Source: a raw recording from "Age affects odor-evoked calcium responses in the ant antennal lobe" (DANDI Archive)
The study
The authors image calcium in the antennal lobe of living clonal raider ants (Ooceraea biroi) during odour stimulation, to ask whether odour coding differs between young, nurse-like ants (about two weeks old) and older, forager-like ants (about two months old). Ants received five general odorants, two alarm pheromones or paraffin oil solvent; odours were at 3% or 48%.

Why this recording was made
It is one of many trials in that comparison, not chosen for what it shows, and may be uneventful. A 15-day-old worker is given 3% ethylpyrazine, a general odorant, triggered from 2.4 to 7.4 s. GCaMP6s in Orco-positive olfactory sensory neurons reports calcium in their axons in the glomeruli. Right antennal lobe, two-photon; up is lateral, right is anterior, though the picture may be rotated or mirrored. Top row: mean of 4 planes 25-70 µm deep; bottom: mean of 4 planes 85-130 µm deep. Left: fluorescence, contrast set per row. Right: dF/F against the first 3 volumes (dark grey none, brighter a rise, black a fall). 40 volumes, 1.21 s apart, 0-47.18 s; 0.385 µm per pixel. Aligned in x and y only: depth shifts can cause flicker or mottling, and bleaching is uncorrected. Glomeruli outside these planes are missed.

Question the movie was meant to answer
Does fluorescence in the glomeruli change around the odour period in this young ant and, if so, where, when and in which direction?

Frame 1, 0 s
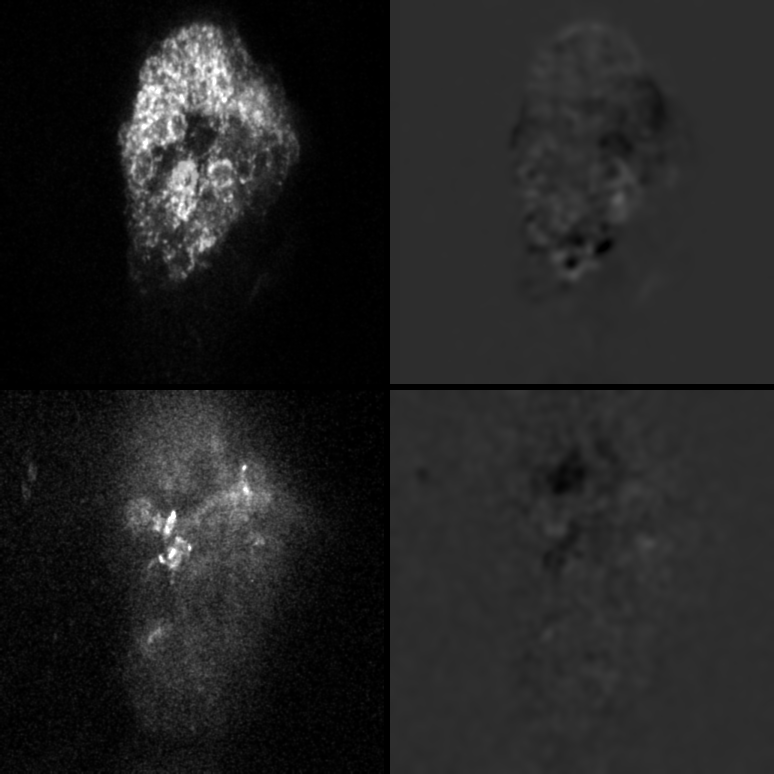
The antennal lobe is the ant's first olfactory relay. Sensory neurons in the antenna send axons into spherical glomeruli, where they synapse onto projection neurons and local interneurons. Other work indicates that each sensory neuron type, defined largely by its odorant receptor, converges on its own glomerulus, and that clonal raider ants have about 500 of them. Odour binding opens receptor-Orco channels, spikes travel down the axons, and calcium enters the terminals. GCaMP6s therefore reports sensory input before local circuits pass it on. The experiment will test which glomeruli, if any, 3% ethylpyrazine recruits in this young worker.

The lobe is now at its pre-odour baseline. In the shallow planes, resting GCaMP6s fills tightly packed axon terminals, some outlining rounded glomeruli around a poorly labelled core that is probably neuropil or tract with few Orco-positive axons. The deep planes are dim, with a few bright, compact or elongated profiles, probably axon bundles or strongly labelled terminals.

No glomerulus shows a clear, isolated calcium rise. The small paired rises and falls, strongest near the medial end of the shallow lobe, fit slight tissue movement better than firing, although spontaneous activity is possible. This volume is also part of its own baseline, so differences should be small.

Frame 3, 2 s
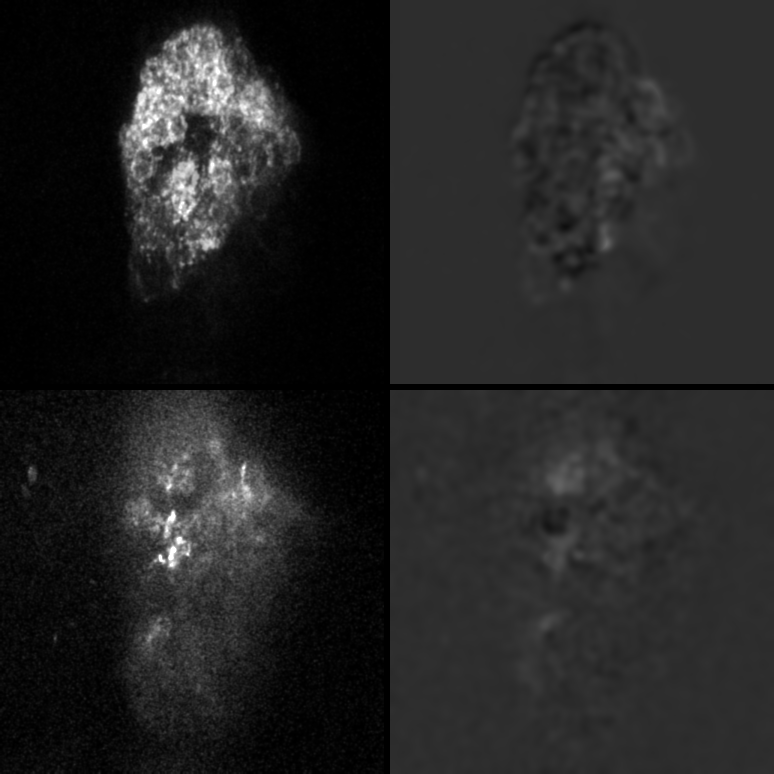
The sensory axons still show no convincing odour response. This volume begins just as the valve is triggered, so little or no ethylpyrazine has probably reached the antenna, and it is the last of the three volumes that define the baseline.

The changes instead suggest that the lobe is shifting in depth. In the shallow planes, the ring of terminals around a glomerulus beside the core loses its crisp outline, while faint glomerular borders come into view at the medial tip. The small rises and falls there change place between volumes, whereas calcium entering one receptor's terminals should brighten a whole glomerulus in place.

In the deep planes, a lateral cluster goes from below to above baseline, and fine bright profiles emerge within it. New structure favours axons moving into the imaged planes, although spontaneous firing remains possible. If this cluster responds to odour, its signal should grow and persist over the next volumes.

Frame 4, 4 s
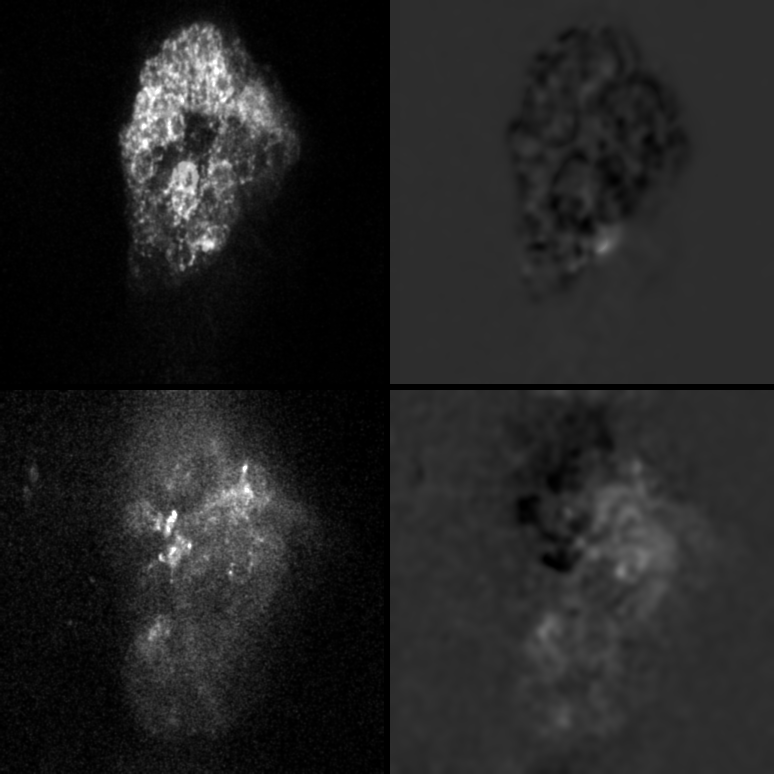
The lobe seems to shift substantially in depth just over a second into the odour, so most of this change is probably not sensory firing. In the deep planes, a broad anterior region rises while lateral and posterior profiles fall. The rise carries curved glomerular outlines, and the lobe's anterior border comes into view, as expected if a different slice of neuropil entered these planes. The faint glomeruli at the shallow medial tip disappear, and much of that layer dims in a mottled pattern. The deep lateral cluster now falls below baseline, failing the test for a growing response.

The best odour candidate is a compact, roughly glomerulus-sized rise at the anteromedial edge of the shallow lobe, strengthening against the surrounding fall. Ethylpyrazine may be driving calcium into terminals there. However, this spot was already bright and slightly raised at 2 s, so movement could contribute. A response should hold its place from one volume to the next while the odour is on; in other young ants given this odour, terminals stay bright for tens of seconds, so it need not fade when the valve closes.

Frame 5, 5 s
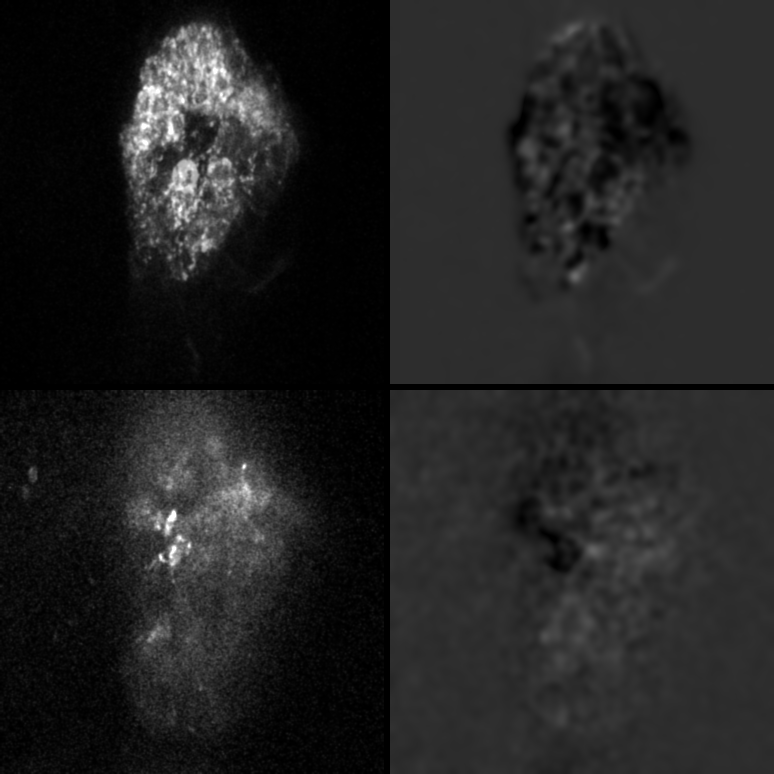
The lobe seems to move in depth again, and the best odour candidate fails while ethylpyrazine is still on. The compact rise at the anteromedial edge of the shallow lobe is gone, and its place is now mostly below baseline. GCaMP6s usually clears over a second or more, so terminals still being driven should not drop that far in one volume; tissue moving out of the planes explains it better. A smaller spot now brightens at the medial tip, but it is new and sits beside a fall, so it probably has the same cause.

Other structures support this. Two rounded glomeruli beside the core regain crisp rings of terminals, and faint curved fibres, perhaps tracheae or stray axons, appear outside the lobe. In the deep planes, the broad anterior rise fades and loses its glomerular outlines. No glomerulus yet shows a sustained calcium rise, although a weak response could be hidden by the movement.

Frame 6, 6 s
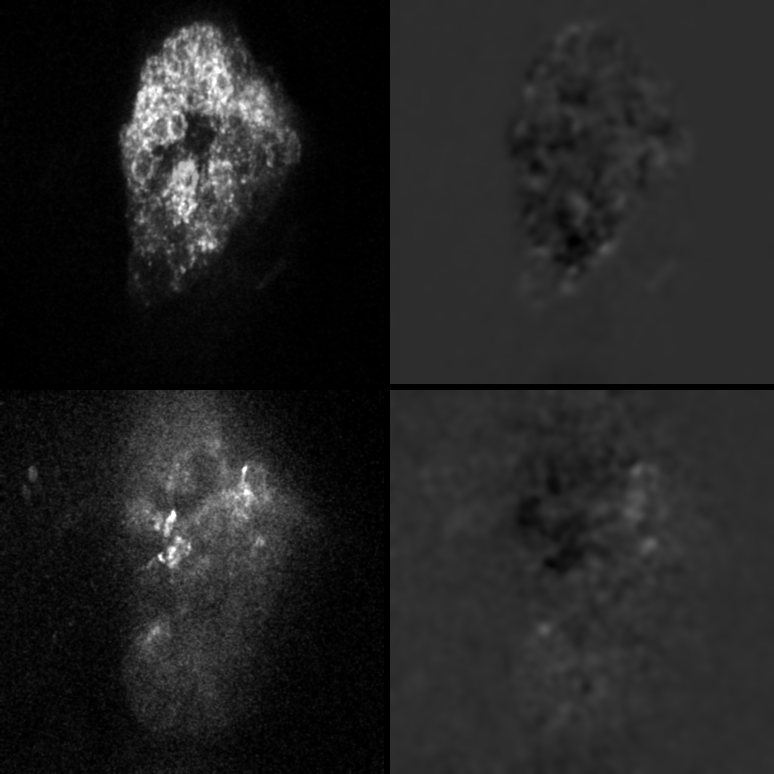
The lobe seems to have moved back toward its baseline depth while the odour is still on, and a new candidate response appears at the shallow anterior edge. Compared with the rest of the shallow lobe, terminals there swing from about 15% below baseline at 5 s to about 20% above it. Ethylpyrazine may be driving calcium into them, but the same edge brightened as much at 2 s, before the odour could act, so returning tissue may contribute. Most other shallow differences shrink, as expected if similar axon terminals are back in the planes. The match is incomplete: terminal rings sharpen posterior to the core, faint glomeruli return at the medial tip, and a patch just lateral to that tip stays below baseline. The tip's bright spot from 5 s weakens, which fits movement better than continuing input.

In the deep planes, an anterolateral group of profiles rises. An elongated bright process lengthens there and rounded outlines appear nearby, so new structure probably accounts for much of the change. A smaller anterior spot, faintly visible at 5 s, is now more distinct. Both candidates need to persist in place as the surroundings shift.

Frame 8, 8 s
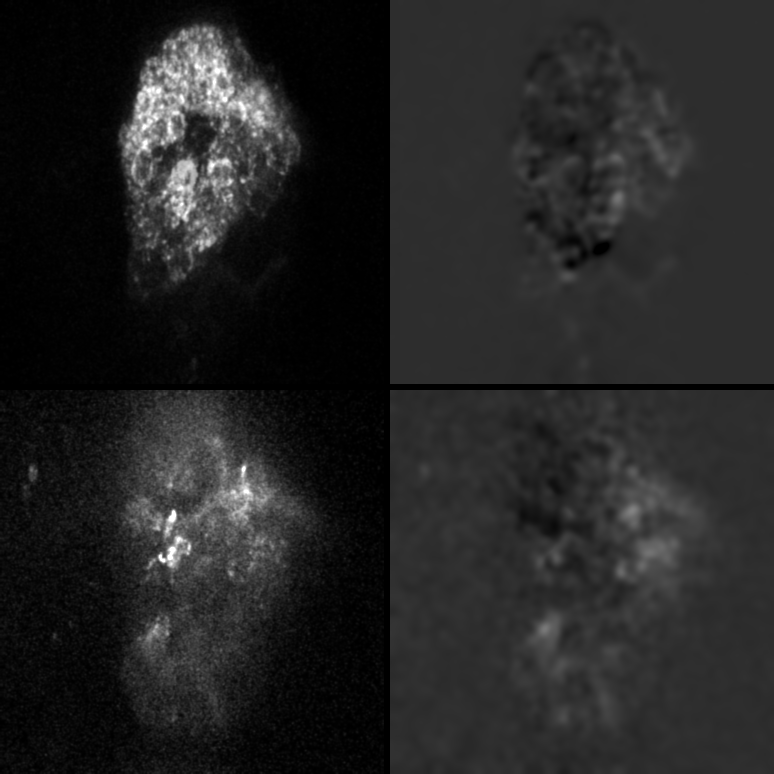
The sensory axons at the shallow anterior edge are now the best candidates for an odour response. Relative to the rest of the lobe, their terminals stay about a third brighter than baseline at 7 and 8 s. At 7 s the shallow layer matches the baseline volumes as closely as those match each other, and most other differences shrink, so depth movement is a weaker explanation for this patch. Two other young ants given the same odour brighten at a similar place from about 5 s, which favours calcium driven by ethylpyrazine, although the glomerulus cannot be matched with certainty. The deep anterolateral rise and the small anterior spot vanish at 7 s, so that candidate fails.

About a second after the valve closes, the lobe seems to shift again. By 8 s a broad anterior rise has reappeared in the deep planes, as at 4 s, with granular and curved profiles coming into view. Shallow anterior glomeruli gain ring outlines, faint fibres reappear outside the lobe, and the medial tip falls sharply. Different tissue entering the planes explains these changes better than an odour-off response. A deep posteromedial profile also brightens, but it was barely raised at 7 s and needs to persist in place.

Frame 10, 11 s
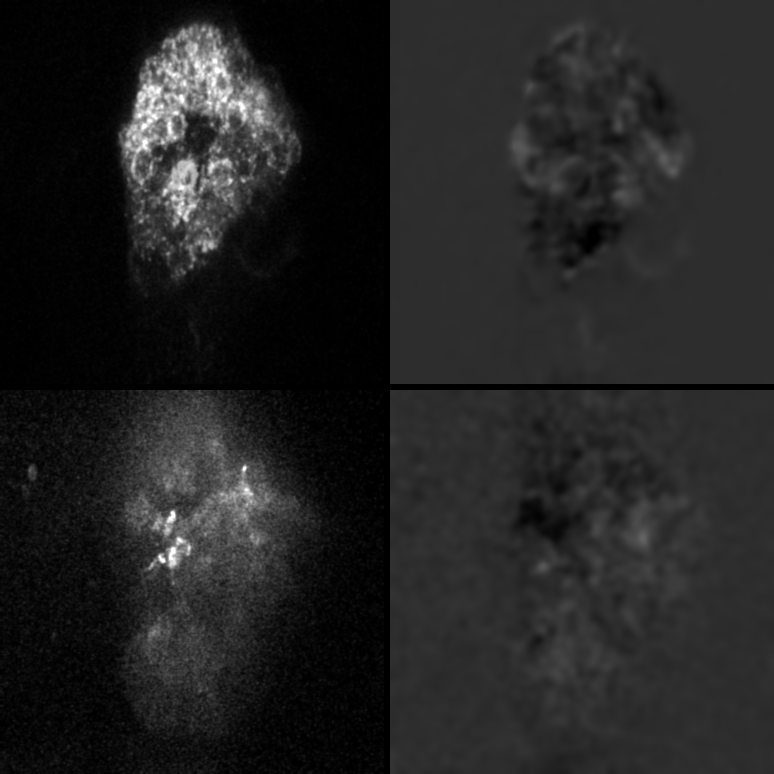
The anterior-edge candidate persists after the odour, while the deep posteromedial one fails as the lobe shifts. Relative to the rest of the shallow lobe, terminals at the anterior edge reach nearly 50% above baseline at 10 and 11 s. They hold their place even as the deep planes change, so lasting odour-driven calcium is plausible there, though movement may inflate the size. A second rise anteromedial to the core, seen at 8 and 10 s, fades by 11 s and looks more like passing tissue.

The deep posteromedial profile brightens at 10 s and resolves into a ring, probably terminals around one glomerulus, while the broad anterior rise spreads and the medial border of the deep neuropil comes into view. By 11 s the ring has blurred and its place is near or slightly below baseline, as most of the anterior rise fades with it. Such a drop in one volume is fast for GCaMP6s, and its timing with distant structures favours shared movement.

A deep posterolateral fall persists, the shallow medial fall broadens, and the faint fibre outside the lobe changes from a streak to an arc. A small rise at the shallow posterior edge appears only about 2 s after the valve closes, beside sharpening terminal rings, so movement is again likelier there.

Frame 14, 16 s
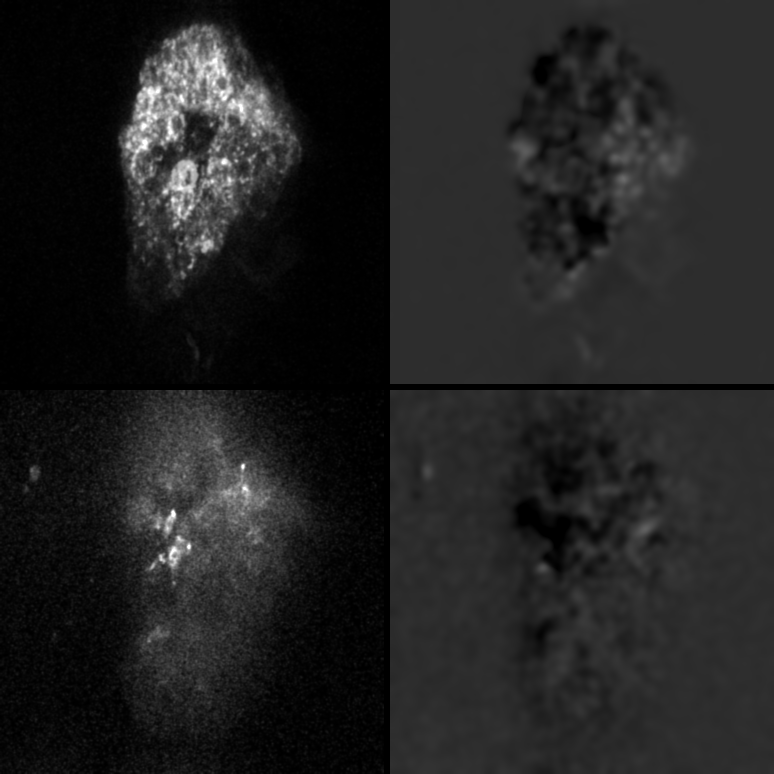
The lobe keeps shifting well after the odour, but the anterior-edge terminals remain bright. Relative to the rest of the shallow lobe they weaken to about 20 to 30% above baseline between 12 and 15 s, then regain about 50% at 16 s, always in the same place. This persistence supports a lasting response to ethylpyrazine, while the renewed strengthening without another stimulus suggests that movement changes its apparent size.

At 15 s the deep planes again show a broad anterior rise with a glomerulus-like ring, along with the posteromedial profile seen at 10 s, and both largely disappear by 16 s. The return of this distant pair without a new odour suggests the same tissue is moving in and out of the planes, perhaps with the ant's own muscle or haemolymph movements. A small isolated profile outside the deep lobe also shifts, independent evidence of movement.

Two other small rises last: one at the posterior edge of the shallow lobe, compact at 12 and 13 s, and a deep anterior spot that changes shape. Prolonged calcium is possible, but both appear amid shifting structure. The deep lateral and posterior falls persist and strengthen unevenly, fitting an incomplete return to baseline depth better than bleaching alone.

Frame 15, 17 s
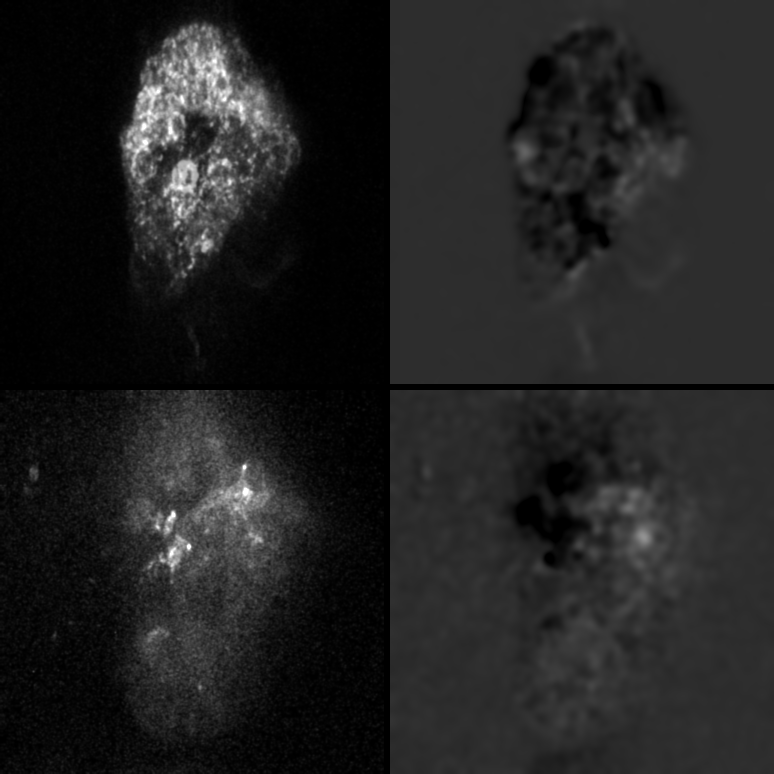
The lobe seems to shift once more, about 10 s after the odour, giving the deep anterior neuropil another broad rise without a new stimulus. An elongated process, probably an axon bundle, becomes continuous toward the bright anterolateral profiles, and the posteromedial profile sharpens as the fall there shrinks. A new rounded fall also opens laterally. In the shallow lobe, terminal rings sharpen anterior to the core, the anterolateral edge drops below baseline, and the faint fibres outside the lobe grow clearer. Such coordinated change across both layers fits different tissue entering the planes better than delayed sensory firing.

The shallow anterior-edge terminals, by contrast, stay raised in place beside that anterolateral fall, still over 40% above baseline relative to the rest of the lobe, so lasting calcium after ethylpyrazine remains plausible. The deep anterior spot changes from an oblique streak to a compact, brighter patch over a small profile that is now more distinct, which argues against steady input to one glomerulus. The shallow posterior rise also stays in place, though a lasting depth offset would look the same.

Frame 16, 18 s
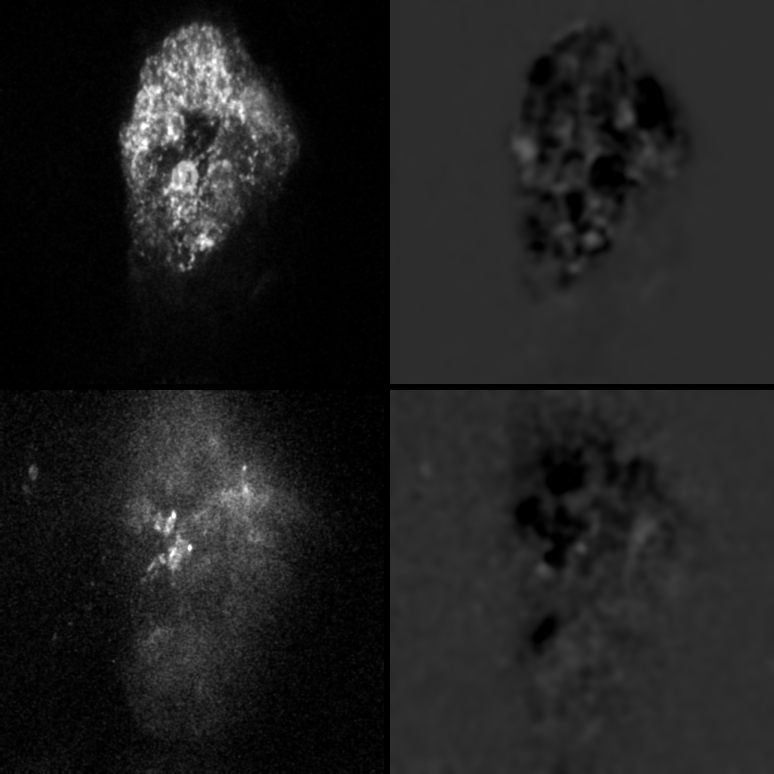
The lobe seems to slip back out of its 17 s position, about 11 s after the odour, and the anterior-edge rise shrinks with it. Relative to the rest of the shallow lobe, those terminals fall from over 40% to about 10% above baseline in one volume. That is too abrupt for GCaMP6s clearing alone, so depth sets much of their apparent strength, although a response could continue beneath the movement.

The deep anterior candidate no longer looks like sensory input. Its compact patch dims and becomes an oblique streak again, as at 16 s. One receptor's terminals should brighten and fade in a fixed shape, so different parts of a process, probably an axon bundle, are more likely moving through the planes. The rest of the broad anterior rise goes with it, partly replaced by new anterolateral falls. The posteromedial profile also blurs, leaving an elongated fall.

In the shallow lobe, a glomerulus anteromedial to the core loses its ring and drops well below baseline, while terminals near the medial tip switch from a fall to a small rise. The faint fibres outside largely vanish. The shallow posterior rise holds its place, but its late onset leaves a lasting depth offset at least as likely as prolonged activity.

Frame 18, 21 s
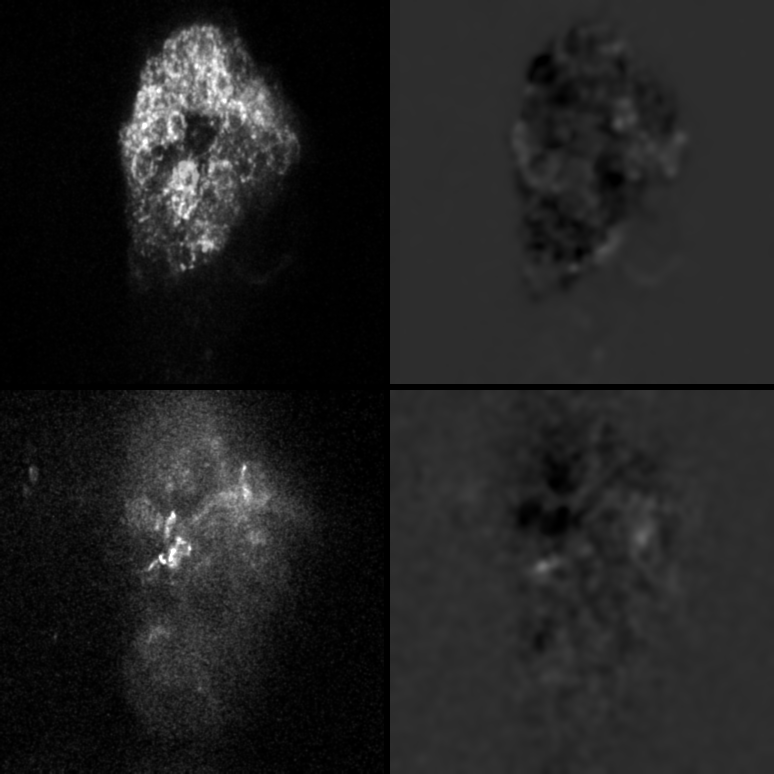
The lobe drifts partway back toward its baseline position about 13 s after the odour, and the anterior-edge rise partly recovers with it. Its terminals return to about 25% above baseline relative to the rest of the shallow lobe, as expected if a lasting response is seen better from this depth, although returning tissue alone could do the same. Falls shrink across both layers, including the deep posteromedial one and those at the shallow anterolateral edge. Lost calcium signal would not recover together in such scattered glomeruli, so returning tissue is likelier. Terminal rings sharpen just posterior to the core, and the faint fibre outside the lobe returns as an arc, as at 11 s.

The deep anterior spot goes from a streak to a diffuse patch and then a compact one, repeating its earlier change without a new stimulus. At the medial end of the bright posterior cluster, a small rise strengthens over three volumes. Spontaneous calcium entry is possible, but the rise lengthens along an oblique process, probably an axon bundle, that comes into clearer view. The shallow posterior rise weakens and spreads into a thin rim, which fits a shifting lobe edge better than prolonged activity in one glomerulus.

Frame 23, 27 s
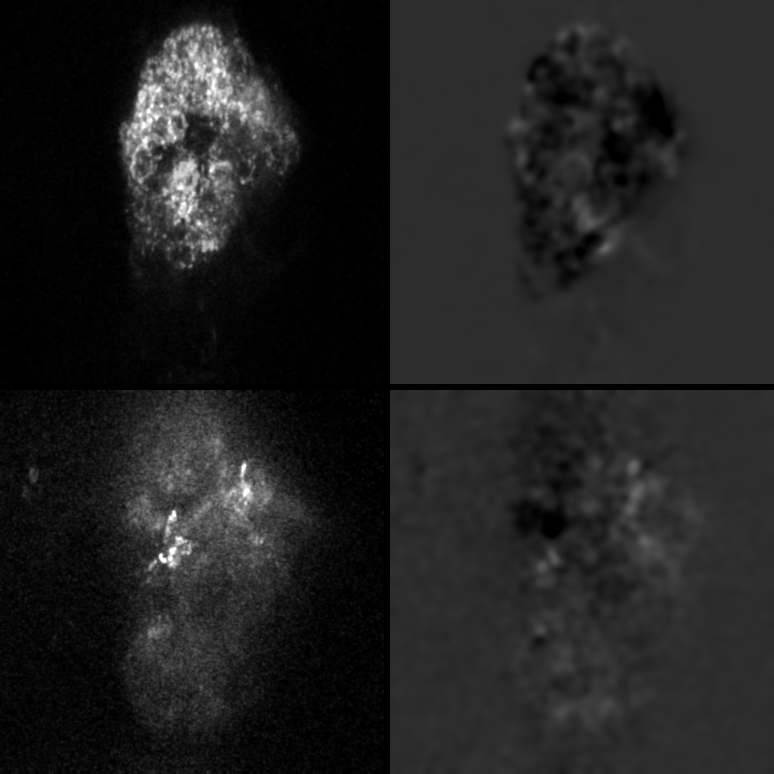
The lobe keeps shifting 14 to 20 s after the odour, with no new convincing response. The anterior-edge terminals stay raised in place, by about 30 to 40% relative to the rest of the shallow lobe from 22 to 24 s, then by only 13% at 25 s as the neighbouring anterolateral edge falls. Their persistence fits lasting calcium, but the shared drop again shows movement acting on them.

At 23 s a rounded, roughly glomerulus-like patch briefly rises in the deep lateral neuropil. Spontaneous firing could brighten one receptor's terminals this way, but granular profiles come into view there while shallow terminals near the medial tip change sharply. By 24 s the patch is more diffuse, and at 25 s it is below baseline, so tissue passing through the planes is likelier.

Also at 25 s a small rise appears beside a fall at the anteromedial edge, as expected if the lobe's border moved. It and the anterolateral fall persist at 27 s. In the deep planes, the former anterior spot gives way to a beaded rise along the anterolateral process, probably an axon bundle cut differently. Calcium entry into its axons remains possible, but nothing links it to ethylpyrazine.

